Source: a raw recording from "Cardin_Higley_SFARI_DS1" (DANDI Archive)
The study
MeCP2 regulates gene expression; its loss causes Rett syndrome and its excess MECP2 duplication syndrome. The collection was made to compare large-scale neocortical activity in awake, head-fixed control, MeCP2 knock-down and MeCP2 overexpression mice.

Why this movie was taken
It is one excerpt of many, not chosen for its content, from male mouse 102, CRISPR MeCP2 control group. Dorsal neocortex, both hemispheres from above; the picture may be rotated or mirrored. Left: GCaMP fluorescence (470 nm excitation, brighter with pooled neural activity), blood-flow corrected by the authors. Right: dF/F against each pixel's clip mean, -4.2% (black) to +2.8% (white), smoothed. Midline and rear-vein changes are likely residual blood signal; mottling is noise. No motion or bleaching correction was made for this clip. Imaged at 10 Hz, 3 raw frames averaged (0.3 s per frame), 200 frames, 0 to 59.7 s; spatially subsampled, scale not recorded. No stimulus is listed. Wheel speed (2 s means): near zero at 0-4 s, then mostly running at about 20-48 cm/s, with slow or still bins at 28-32 s and 46-48 s, and 15 cm/s at 48-50 s. Face movement: 82-84 at 0-4 s, then mostly 34-47, about 25 at 30-32 and 46-48 s.

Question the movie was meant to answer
How does activity vary across the dorsal cortex over time, and does it change with running or face movement?

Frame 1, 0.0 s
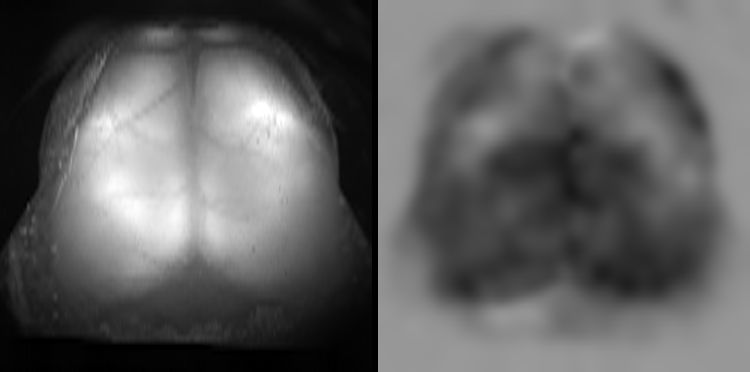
The dorsal neocortex of an awake mouse is seen here as two hemispheres divided by the midline sinus, with the olfactory bulbs probably at the narrow end and visual and retrosplenial cortex toward the wide end. Its neurons carry GCaMP, which brightens when spiking and synaptic input raise calcium, so each pixel pools many cell bodies and much neuropil. Local recurrent circuits, thalamic input, callosal fibres and brainstem and basal forebrain neuromodulators normally couple these areas, and in other mouse studies arousal and locomotion raise activity broadly. The recording asks how that activity follows running and face movement in a control animal with normal MeCP2.

At the start the wheel is nearly still but face movement is high, and most of the cortex sits below its own clip average. The drop is deepest in medial and posterior cortex of both hemispheres, whereas anterolateral patches, probably somatomotor, stay near average, perhaps because facial movement engages them. Since most of the clip is running, this low state may simply be the stationary baseline. Bleaching would make early frames brighter, so it does not explain it; residual blood signal could contribute at the midline. The uneven raw fluorescence reflects expression, illumination and vessels as well as activity.

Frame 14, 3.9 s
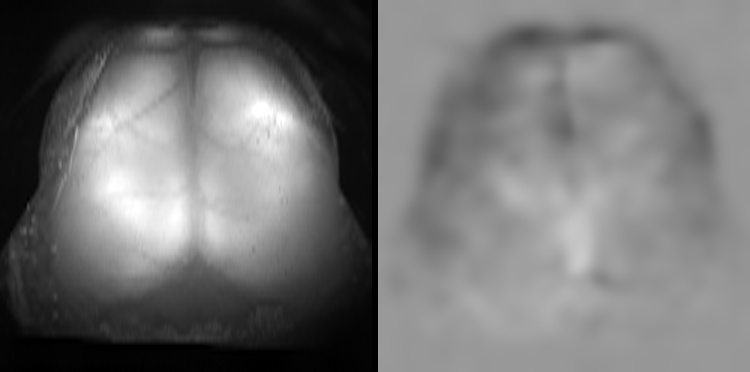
While the mouse stands still the cortex stays low on average, but it does not hold one quiet level. Both hemispheres dip together to about -2.5% at 1.2 s, are still about 1% below their clip average at 1.8 s, come close to it only at 2.1 s, sink again to -1.8% by 3.3 s and recover by 3.9 s. Such fast, bilateral swings suggest input shared by many areas, probably thalamic and neuromodulatory drive spread by callosal and recurrent connections, although imperfect blood correction could add to them, since the anterior midline sinus dips with the tissue.

The areas are not locked together, however. The return at 2.1 s is led by anterolateral patches, probably orofacial or other somatomotor cortex, which rise about 1.4% above average on one side and 0.7% on the other and fade by 3.0 s, while posterior cortex stays about 1 to 1.5% low. Strong face movement in these bins would fit processing of facial motion there. In the lows before and after this burst, paired patches beside the midline, probably limb sensorimotor cortex, are among the lowest tissue, as expected if still limbs give little drive or feedback. By 3.9 s medial and posterior cortex lead instead, just before the running bins begin; this may be rising arousal or preparation to run. The brightest midline strip and the dark spot at its rear end are more likely vascular.

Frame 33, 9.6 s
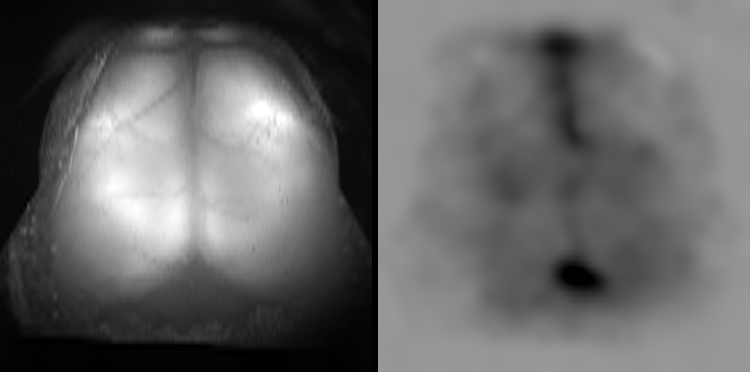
As running begins, posterior cortex fires a strong bilateral burst while anterolateral cortex falls. The rise starts at 4.2 s, when medial posterior cortex, probably retrosplenial, is already more than 1% above its clip average, and peaks at 5.1 s across posterior, probably visual, cortex at about 1.7% in one hemisphere and 2.3% in the other. The anterolateral, probably somatomotor, patches stand 1.2 to 1.3% below average at that moment. Locomotion is known to raise visual and retrosplenial activity through neuromodulators and self-motion signals, which would fit; weaker facial input may contribute to the anterolateral drop. The rear vein also exceeds the scale at 4.2 to 5.1 s, and activity-independent GFP rises about 1% in mouse visual cortex at locomotion onset (PMC12119086), so blood may inflate the burst. At 5.4 to 5.7 s, however, the vein falls below average while visual and retrosplenial cortex stay bright on both sides, so blood alone explains it less well.

The burst fades by 6.0 to 6.3 s, a weaker medial posterior rise returns at 6.6 to 7.5 s, and the contrast is nearly gone by 8.7 s. From 9.0 s the sinus and rear vein darken and both hemispheres fall with them, reaching -1.4% at 9.6 s although running continues. A low cortex is therefore not exclusive to standing still. The drop is deepest along the veins, so a blood-volume transient may account for much of it; a shared neural lull is also possible.

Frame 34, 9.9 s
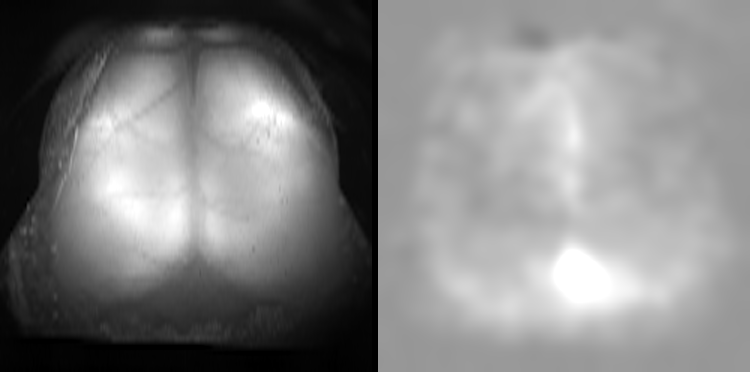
The whole dorsal cortex reverses within 0.3 s. Both hemispheres go from about 1.4% below their clip average to 0.7% above it, while the rear vein swings from beyond the dark end of the scale to beyond its bright end, and most of the midline sinus flips the same way. Because vessel and tissue move together and the vein moves most, I now favour a blood transient over the shared neural lull I allowed at 9.6 s. Activity-driven blood flow usually takes about a second or more to develop, so a faster cause is likelier, perhaps a venous pressure change during running that the blood correction missed; the vessel pattern in the raw fluorescence keeps its place, so a sideways brain shift is not evident.

Neurons may still contribute: GCaMP can rise this quickly, and the posterior and lateral margins of both hemispheres, probably including visual cortex, brighten while some anterolateral patches stay nearer average. One frame cannot separate that pattern from venous signal along the brain margin, and the mouse was already running, so this is not a locomotion-onset response.

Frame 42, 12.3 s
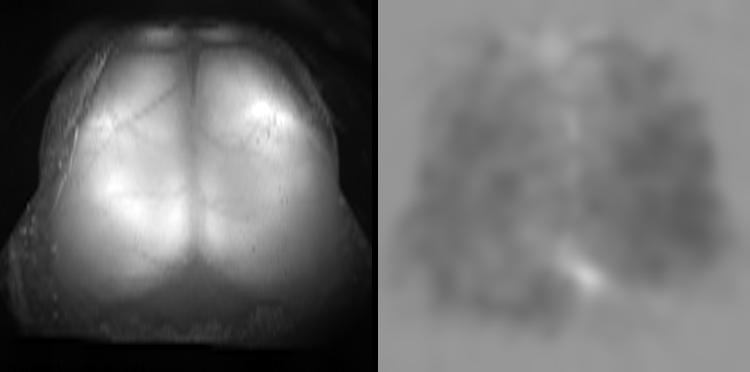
Activity now seems to pass between cortical regions before the whole cortex falls below its clip average. At 10.2 s posterior cortex, probably visual areas, rises on both sides. By 10.8 s that rise has gone, and paired patches beside the midline, probably limb sensorimotor cortex, stand out, persisting at 11.1 s and fading by 11.4 s. These patches lie away from the sinus and are bilaterally matched, so neural activity explains them better than venous signal. Callosal links and shared input from running limbs could pair them. The posterior rise also gives the neural contribution I allowed at 9.9 s more weight.

By 12.0 s both hemispheres dip, and at 12.3 s the drop deepens, strongest laterally, while the rear vein stays bright. Unlike at 9.6 s, tissue and vein diverge, so a shared vascular swing fits less well. A broad neural lull is plausible, but delayed blood-volume increase left uncorrected could also darken tissue. Running continues in these bins, so locomotion alone does not hold activity high.

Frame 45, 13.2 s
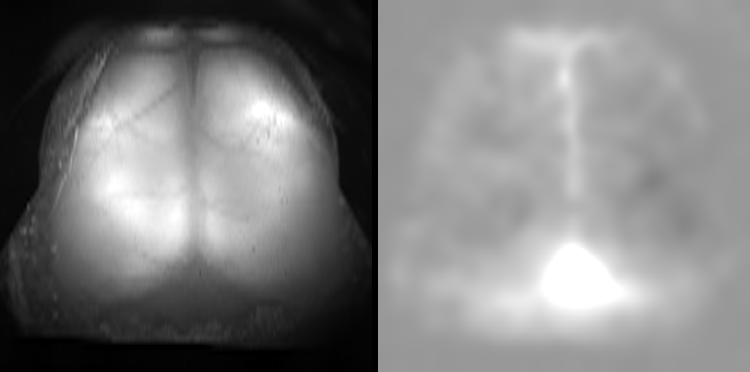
The shared low state ends in two steps that probably have different causes. Both hemispheres stay below their clip average through 12.6 s, most deeply in lateral cortex, then climb partway back by 12.9 s while the rear vein's signal fades. Because the tissue rises as the vein falls, renewed shared excitation of cortical neurons is plausible, though clearance of uncorrected blood could look similar.

The next 0.3 s looks vascular. At 13.2 s the rear venous confluence exceeds the bright end of the scale, and the midline sinus, anterior border and posterior margin brighten with it, while most cortex only returns near average. This pattern follows the large veins and brain edges rather than cortical areas. In other mice, locomotion onset quickly lowers haemoglobin in the veins draining to the sagittal sinus and in meningeal veins (PMC11931294), and less absorbing blood would brighten these vessels as seen here, although this mouse was already running. The surface vessels do not visibly slide, so a change of brain position is not needed. The resemblance to 9.9 s makes me less willing to assign that earlier marginal brightening to visual cortex.

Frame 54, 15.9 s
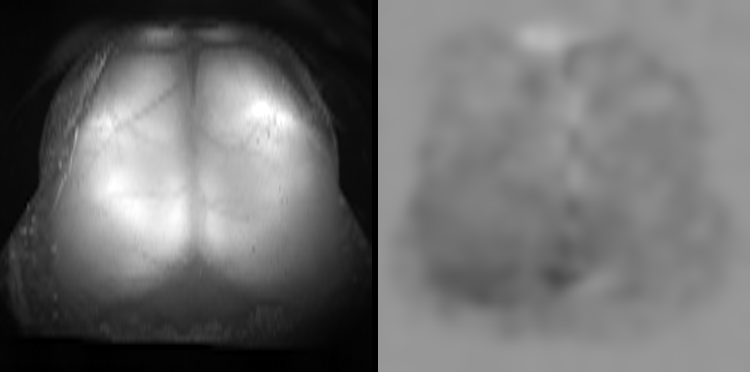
The venous signal drops and surges again, then posterior cortex rises and falls back within about 1.2 s. The rear confluence stays beyond the scale to 14.1 s, falls partway at 14.4 s and surges again at 14.7 and 15.0 s, so the veins fluctuate in steps rather than clearing slowly. Through 14.4 s most cortex hardly changes, at 0.3 to 0.5% above average, which suggests vessel signal moving apart from neurons.

At 14.7 s the whole cortex rises about 1%, and by 15.0 s the rise concentrates in posterior cortex, probably visual and neighbouring areas, at about 2.2% in one hemisphere and 1.3% in the other. At 15.3 s the confluence drops below average, yet the stronger hemisphere's posterior cortex stays near 1.9%. Opposite signs in vein and tissue make a burst of neural activity the better reading, with callosal or thalamic input sharing part of it across the midline. Activity is back near average by 15.6 s, and at 15.9 s most cortex falls below it, deepest at the posterior margin of that same hemisphere. Reduced excitation after the burst, or delayed blood-volume increase, could produce this. Running continues in these bins, so neither swing marks its start or stop.

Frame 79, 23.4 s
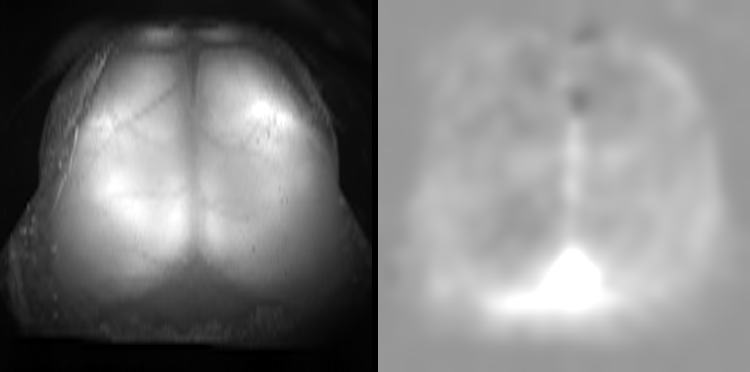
Posterior medial cortex settles into repeated lows during continued running, while the rear venous confluence swings widely. At 17.1 s the confluence is bright although most cortex is below its clip average. From 17.7 s posterior medial cortex, probably retrosplenial and visual areas, falls about 1% below average in both hemispheres as anterior cortex approaches its own, and the low deepens to about 1.4% at 18.3 s when the confluence goes almost to the dark end of the scale. The confluence then surges bright at 18.9 s, goes dark again at 19.5 s and is bright once more by 20.1 s. The retrosplenial signal rises and falls partly with these swings, but it is still about 0.9% low on one side and 0.7% on the other at 21.0 s, when the confluence is near average, with neighbouring visual cortex lower in one hemisphere. Reduced local excitation could explain this, as could slow, uncorrected blood-volume change. Running alone therefore does not sustain the posterior rise I linked to locomotion onset.

At 23.1 to 23.4 s the confluence saturates, and much of the sinus, dark at 22.2 s, brightens together with the lateral margins. This resembles 13.2 s and again favours a venous cause. Any signal in the probable limb areas beside the sinus is too faint here to set apart from the general brightening.

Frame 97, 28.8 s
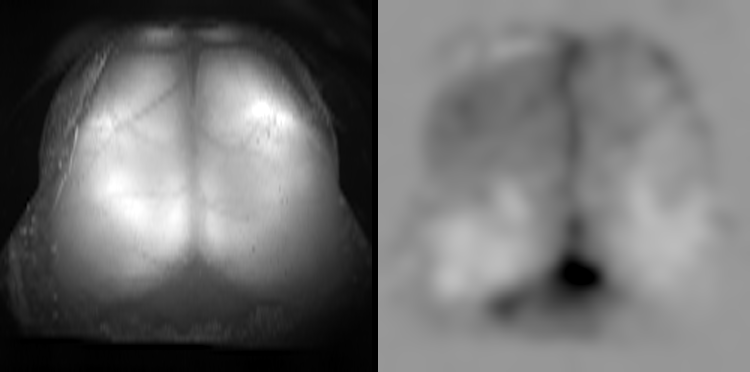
Activity first sweeps from lateral cortex to the whole dorsal surface during fast running, then splits between regions as the mouse slows. At 23.7 s a posterolateral patch rises to 2.4% in one hemisphere, with a weaker partner in the other, before the anterior sinus brightens. By 24.0 s the whole cortex stands about 1.8% above average, and the sinus and anterior border peak only at 24.3 s. A focal, paired start ahead of the sinus suggests that lateral sensory neurons lead a shared burst, although the confluence is already saturated. Cortex settles by 24.9 to 25.2 s, rises modestly at 25.8 s and dips at 27.0 s with the anterior border. The confluence is mostly bright but briefly dark at 26.4 s.

The split begins at 28.5 s. By 28.8 s, in the first slow or still bin since running began, posterolateral patches in both hemispheres, probably visual and neighbouring areas, stand about 0.7% above their clip average. Anterior, probably motor and somatosensory, cortex falls, more deeply in one hemisphere. Less limb-related drive could quiet frontal areas, while visual cortex may be driven by a separate burst. Because the sinus and confluence darken as these patches brighten, venous signal explains the patches poorly. The reversal of the confluence falls close to the slowing, which fits veins refilling as locomotion ends.

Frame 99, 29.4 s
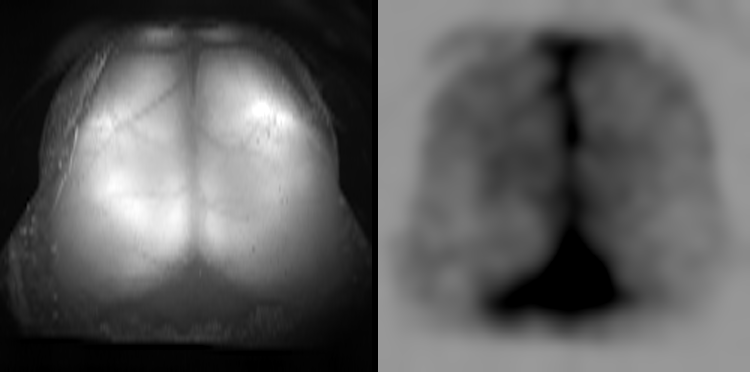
The regional split proves brief: within 0.6 s the posterolateral rise, probably visual, fades and cortex in both hemispheres falls about 1.9% below its clip average. My reading at 28.8 s of activity dividing between areas therefore held only for a moment. At 29.1 s the posterior patches are weaker but still visible, and anterior cortex remains lower on one side. By 29.4 s the deficit is nearly bilateral and reaches central and medial cortex. As the mouse is slow or still in this bin, falling neuromodulatory drive and less limb feedback could quiet neurons broadly, and a fade over several hundred milliseconds suits calcium and GCaMP decay.

The veins change more than the tissue. The dark confluence expands along its lateral branches, and the midline sinus darkens along its length. In other mice, locomotion onset lowers haemoglobin in large midline and meningeal veins (PMC11931294), so these vessels probably refill on stopping and absorb more light. Uncorrected blood may thus deepen the apparent cortical drop, especially medially.

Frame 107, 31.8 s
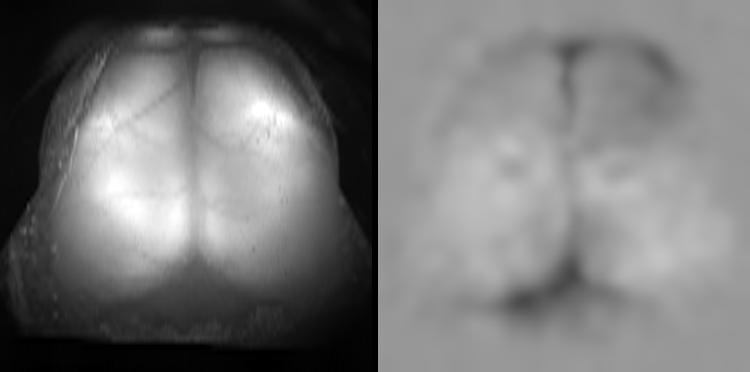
The pause holds the cortex in a deep low that ends abruptly. Both hemispheres are already about 2.3% below average at 29.7 s, ease slightly at 30.3 s, and reach their lowest, about 2.5% down, at 31.2 s. During this floor the deficit sharpens into paired patches beside the midline, visible from 29.7 to 30.0 s and most distinct at 30.3 to 30.9 s, at the same place as the probable limb sensorimotor areas of 10.8 s, while anterolateral cortex is less affected. Loss of limb feedback and motor drive would quiet these areas together. This fits other mice, in which steady walking raises somatosensory areas most relative to rest (PMC10120783). Their symmetry away from the sinus gives neurons a larger share of the medial drop than I allowed at 29.4 s. The sinus and confluence are at the dark end of the scale too, so blood probably still adds, most strongly to retrosplenial tissue next to the confluence.

The low then reverses within 0.6 s. By 31.5 s cortex has climbed to about 0.8% below average, and at 31.8 s central and posterior cortex exceed average on both sides, with anterior cortex slightly low on one. Small dark cores persist within the paired patches, as if they recover last. As at 3.9 s, the rise comes just before a running bin, so arousal or preparation is plausible, but the veins' simultaneous recovery could inflate it.

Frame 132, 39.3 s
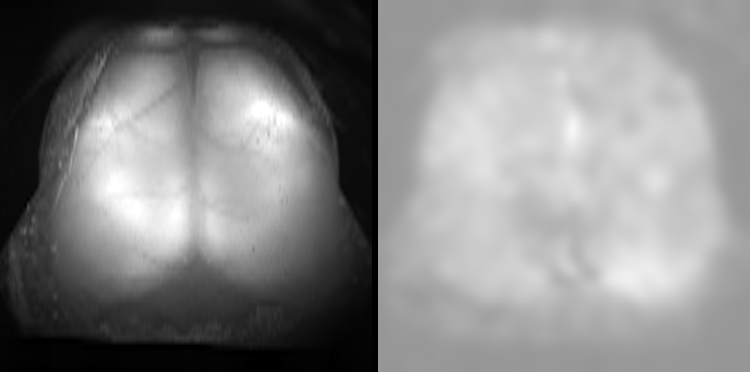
As running resumes, activity rises across almost the whole dorsal cortex and moves from central to medial posterior areas. At 32.1 s both hemispheres stand about 1.2% above average, highest in the probable limb areas and one posterior hemisphere, so the areas that were quietest in the pause rebound strongly. By 32.7 to 33.0 s the peak, nearly 2%, lies in medial posterior cortex, probably retrosplenial and neighbouring visual areas. The same region rose at the first running onset, and the confluence is near average, so a locomotion-related neural response gains support. This time anterior cortex joins in, so the regional trade-off at 5.1 to 5.7 s is not a fixed feature of starting to run.

The rise does not last. At 33.6 s both hemispheres dip, with one retrosplenial area spared; they recover by 33.9 s, and the sinus brightens at 34.2 s. Both are low again at 35.4 s as the confluence falls to the dark end of the scale. Tissue is back above average by 36.0 s while the confluence is still below its own, so the two are partly separate, but a second fall at 37.2 s, mostly posterior, again coincides with a very dark confluence. From 38.4 to 39.3 s activity is high broadly at about 1.4 to 1.5%, strongest in posterior, probably visual, cortex. Shared arousal drive during running could explain this, but its near-uniform spread also fits falling, uncorrected blood volume.

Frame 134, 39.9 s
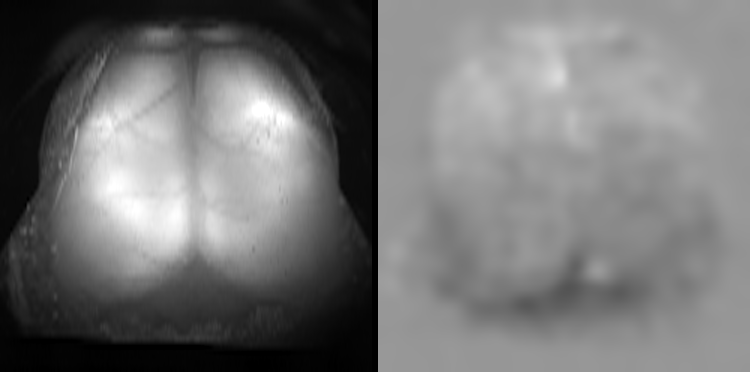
The broad rise collapses within 0.6 s, and posterior cortex loses more than anterior cortex. By 39.6 s both hemispheres have fallen partway but remain about 1% above their clip average, and the posterior patch that led at 39.3 s, probably visual, has largely faded. At 39.9 s posterior and lateral cortex drop to or below average on both sides, while anterior, probably motor, cortex stays about 0.5% above. A brief shared burst ending as calcium clears and GCaMP decays would fit this speed, with frontal activity outlasting it. Slow blood-volume change, which I offered at 39.3 s, fits less well.

The deepest loss has a different likely cause. It follows the posterior brain margin and the rear veins, and a small bright spot sits against dark tissue at the confluence. The surface vessels do not visibly slide, so a venous pressure or volume change is the likelier reason, and it may exaggerate the posterior drop. Running continues in these bins, so stopping does not explain the fall.

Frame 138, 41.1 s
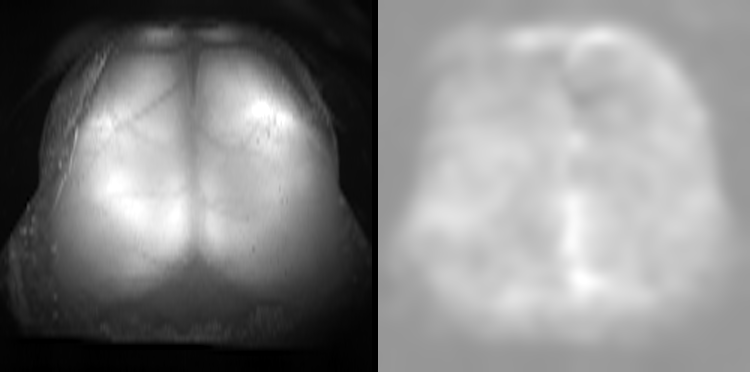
The cortex swings from a shared low to a shared high within 0.9 s, while the mouse keeps running. At 40.2 s the fall deepens, most in posterior and lateral cortex of one hemisphere, about 1.4% below average, and anterior cortex has now dropped to about average, so the frontal activity I described at 39.9 s outlasted the posterior loss by only about 0.3 s. That same posterolateral region recovers last and is still low at 40.5 s. A lag confined to one hemisphere could reflect uneven excitation of probable visual cortex.

By 41.1 s both hemispheres stand about 1.3% above their clip average almost uniformly. Shared arousal or thalamic drive could recruit neurons this quickly, but the venous confluence brightens first, strongly by 40.8 s, followed by the rear sinus, and the anterior and lateral brain borders brighten too. Falling venous blood volume therefore probably contributes substantially. This is the second broad high in about two seconds of steady running, so running speed alone does not set the moment-to-moment level.

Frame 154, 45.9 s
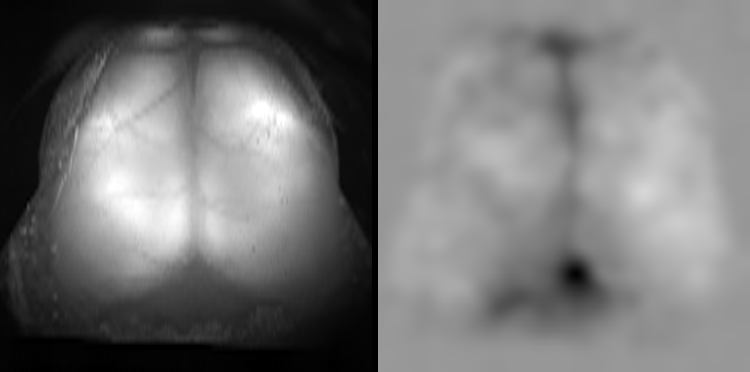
As the mouse nears its second pause, veins and cortex part ways, repeating much of what happened around 28 s. First, the shared high peaks at 41.4 s, about 1.9% and strongest in medial posterior cortex, with the sinus bright, then fades to the clip average by 42.6 s while running continues. The venous confluence then stays at or near the bright end of the scale from 43.2 to 45.3 s, while cortex rises diffusely to about 1.1% until 44.4 s. That pattern again suggests venous change more than regional activation.

By 45.0 s cortex is back near average although the confluence is still bright. At 45.9 s the confluence, posterior margin and sinus are dark, yet lateral and central patches exceed average in both hemispheres. Opposite signs make venous signal a poor explanation, so neurons in probable parietal, somatosensory and visual cortex may be active as the mouse decelerates. The patches are not mirror-matched, and the anterior drop of 28.8 s is weak here, so that frontal loss is not a fixed part of slowing. Stopping probably alters venous pressure, since both reversals fall near the slow bins, whose 2 s averages leave the order uncertain.

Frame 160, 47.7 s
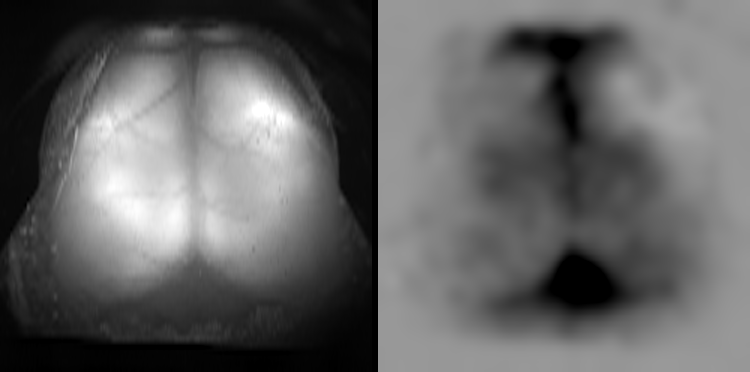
The second pause repeats the cortical sequence of the first, at a faster pace and to a shallower floor. At 46.2 s posterolateral cortex, probably visual, peaks at about 1.8% in one hemisphere and only weakly in the other. It fades by 46.5 s, and by 46.8 s most cortex is about 1.2% below its clip average. From 47.1 s the deficit concentrates in paired patches beside the midline, about 2.4% down by 47.7 s, matching the probable limb sensorimotor areas that fell in the first pause and that were among the lowest tissue in the opening still bins. This recurrence strengthens the link between standing still and reduced limb feedback or motor drive, though there are few examples.

Meanwhile the confluence, anterior border and sinus darken progressively, probably as venous pressure or volume changes, so uncorrected blood may deepen the medial drop. It does not explain everything: at 47.7 s an anterolateral patch in one hemisphere, probably frontal or somatosensory, climbs to or slightly above average while its partner is about 1% low. Face movement is low in this bin, so my suggestion that such anterolateral rises follow facial movement fits poorly here.

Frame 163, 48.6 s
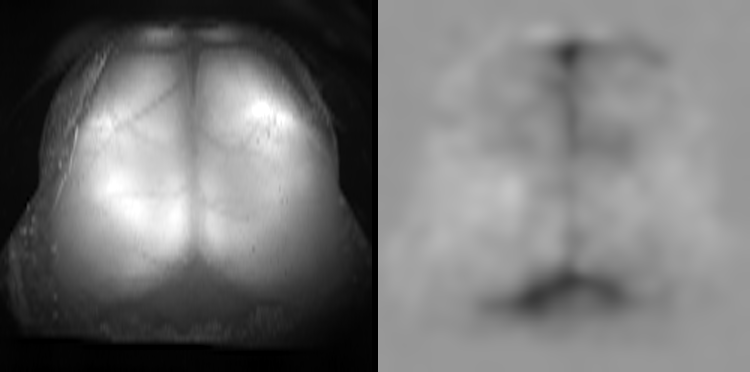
The second pause ends as the first did: the broad low state lifts within about 0.6 s, and the probable limb sensorimotor areas are the last to recover on one side. At 48.0 s the paired medial patches are still about 2.3% low, and the anterolateral patch, probably frontal or somatosensory, stays near average in one hemisphere. Cortex climbs partway by 48.3 s. By 48.6 s posterior and lateral areas exceed average in both hemispheres, most in a probable parietal patch on one side. The limb patch on that side has recovered, while its partner is still about 0.3% low and weak dips remain at the anterior end of the earlier deficit on both sides. It is therefore not simply the patches' cores that lag, as I suggested at 31.8 s. The intermediate wheel speed in this bin suggests running is resuming, so renewed arousal could excite posterior cortex before limb-related drive is fully restored.

The veins recover too, which may inflate the rise. The sinus is at its darkest at 48.0 s, then fades, and the dark confluence shrinks to an arc along the posterior margin, probably through falling venous pressure or volume.

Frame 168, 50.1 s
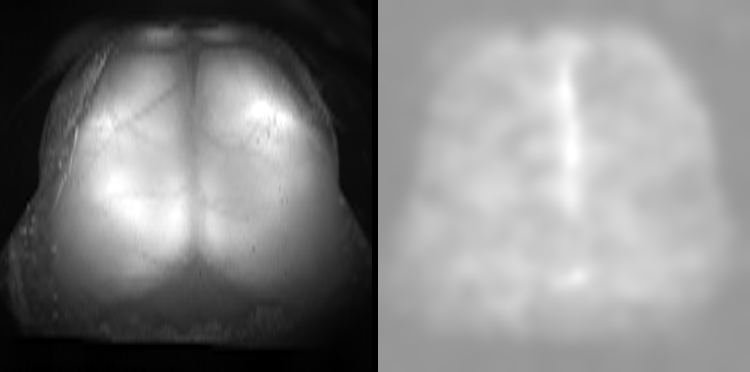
As the mouse starts running again, the probable limb sensorimotor areas rejoin the rest of the cortex. Anterior and medial tissue is still slightly low at 48.9 s, but by 49.2 s it exceeds its clip average and the dips are gone. This follows the posterior and lateral recovery by about 0.6 s, which fits renewed motor drive and limb feedback. The confluence darkens again meanwhile, reaching its darkest of this resumption at about 49.5 s, so it cannot explain this rise; the anterior sinus, however, brightens in step with the neighbouring tissue, so blood may still help.

Medial posterior cortex, probably retrosplenial, stays near average at 49.2 to 49.5 s and does not lead this time, so the early rise there at the first two running onsets is not consistent. A probable parietal patch in one hemisphere stands out at 49.8 s instead.

At 50.1 s both hemispheres are about 1.3% high, almost uniformly. Arousal could recruit neurons this broadly, but the sinus approaches the bright end of the scale and the confluence flips bright within 0.6 s, so a fall in venous blood probably inflates the rise.

